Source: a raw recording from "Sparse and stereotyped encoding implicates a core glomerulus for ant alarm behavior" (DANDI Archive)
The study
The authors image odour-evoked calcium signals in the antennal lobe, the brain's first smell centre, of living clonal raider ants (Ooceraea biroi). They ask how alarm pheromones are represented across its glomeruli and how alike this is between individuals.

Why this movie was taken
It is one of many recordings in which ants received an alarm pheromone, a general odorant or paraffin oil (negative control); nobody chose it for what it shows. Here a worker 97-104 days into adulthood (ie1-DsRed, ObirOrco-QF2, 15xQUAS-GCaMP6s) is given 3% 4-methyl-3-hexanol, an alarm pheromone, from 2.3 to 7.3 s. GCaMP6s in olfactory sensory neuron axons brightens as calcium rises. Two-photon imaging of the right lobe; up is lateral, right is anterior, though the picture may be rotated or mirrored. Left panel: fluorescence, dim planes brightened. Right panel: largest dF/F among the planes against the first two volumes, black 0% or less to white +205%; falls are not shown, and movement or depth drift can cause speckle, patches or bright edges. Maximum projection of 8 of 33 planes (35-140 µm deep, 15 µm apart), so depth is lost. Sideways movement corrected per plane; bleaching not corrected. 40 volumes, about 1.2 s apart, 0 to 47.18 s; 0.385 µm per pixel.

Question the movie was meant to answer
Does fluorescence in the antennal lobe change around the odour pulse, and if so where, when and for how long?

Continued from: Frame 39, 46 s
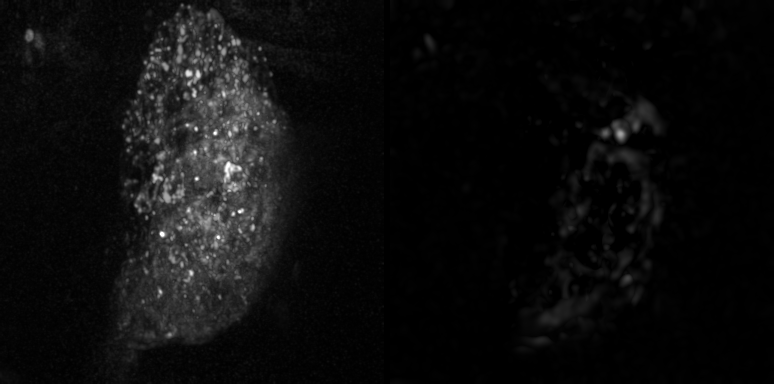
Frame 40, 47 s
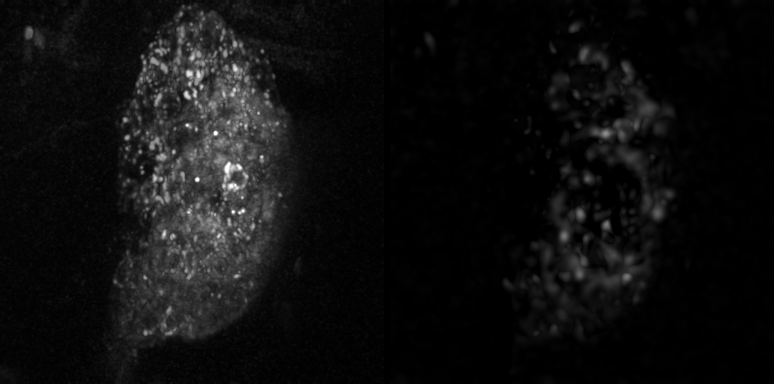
Sensory axons of the ring-shaped glomerulus show no recognisable rim about 40 s after nominal odour offset, but this last volume cannot test whether they have reached rest. The brain has probably shifted in depth again: the resting clump opens into a ring of granules and several bright puncta vanish in raw fluorescence, as the halo around the lateral dark hole and the medial mesh return. Isolated spots medial to the clump do not form a glomerulus, so late recruitment remains unconvincing.

The lateral site's axons keep a faint lobed outline, so some raised calcium may remain there. Its main body dims while the small spot just posterior brightens into the bar, further support for the bar being a neighbouring structure.

Overall, the movie supports input to three glomerulus-sized sites, the ring, the lateral site and the medial patch, and probably to a fourth, posterior one that shows only at some depths. They rise around the nominal odour offset. The ring and the lateral site outlast it by tens of seconds, while the medial and posterior signals fade sooner. Movement leaves exact endpoints, and any weaker responses, unresolved.

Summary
Olfactory sensory neurons detect odour through Orco-containing receptors and carry spikes into the antennal lobe, where, in insects generally, axons sharing a receptor converge on one glomerulus. GCaMP6s here reports calcium in those axons, the lobe's input. At 0 s the lobe is at its own baseline. At 6 s, late in the nominal 2.3-7.3 s pulse of 4-methyl-3-hexanol, a faint ring appears medial to the brightest resting clump. By 8 s sensory axons in this glomerulus respond strongly (about 140%), and a lateral site and a two-lobed medial patch brighten with them. A posterior patch is seen at 10-12 s. The ring holds its plateau until about 16 s, then declines slowly: in clear views about 115% at 17 s, 95% at 21 s, 66% at 29 s, 19% at 39 s and under 5% at 46 s. The lateral site fades more slowly here, the medial patch faster. Mesh, halos, compact spots and a bar beside the lateral site repeatedly come and go, probably because the brain shifts in depth.

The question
The movie answers this largely. Fluorescence rises in three sites, the ring, the lateral site and the medial patch, and probably in a posterior fourth; each rise holds when volumes at similar depth are compared. The first three also respond at 6-8 s in two further recordings of this ant, at 3% and 48%. The rise begins late in the nominal pulse and outlasts it: the ring's by some 30 s, falling below half its plateau by 29 s, and the lateral site's to the end of the movie. The exact ends cannot be timed, because the displaced views at 41-44 and 47 s do not test for rest. Most of the lobe shows no convincing response, in line with the few glomeruli that alarm pheromones excite in a companion study (PMC11265976), although movement could hide weak ones. Without a paraffin oil recording, this trial cannot establish that the response is specific to this odour.

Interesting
1. Sensory axon calcium long outlasts the nominal pulse. This could mean lingering pheromone, continued firing or slow calcium clearance in the terminals. I am confident that it persists, since it repeats in this ant, but not why. Measuring odour with a photoionisation detector, recording from sensilla, and comparing paraffin oil and other odours would help separate these.

2. The responding glomerulus has a bright rim and dim core. Sensory terminals may concentrate in its shell, as in honeybees (PMC4148592), leaving the core to other neurites. I am moderately sure, since the rim shows in raw fluorescence and recurs in several aligned views, but projection and depth shifts could shape it. Single-plane imaging and immunostaining of sensory axons with synaptic markers would test this.

3. The sites fade at different rates: medial first, then the ring, then the lateral site. This could mean receptor types that differ in sensitivity or adaptation. I am fairly confident that the medial patch fades before the ring, but not that the lateral site lasts longest, because in the 3% repeat in this ant the lateral site fell before the ring. Finer depth sampling with motion correction in three dimensions, repeated trials and a range of concentrations would test it.

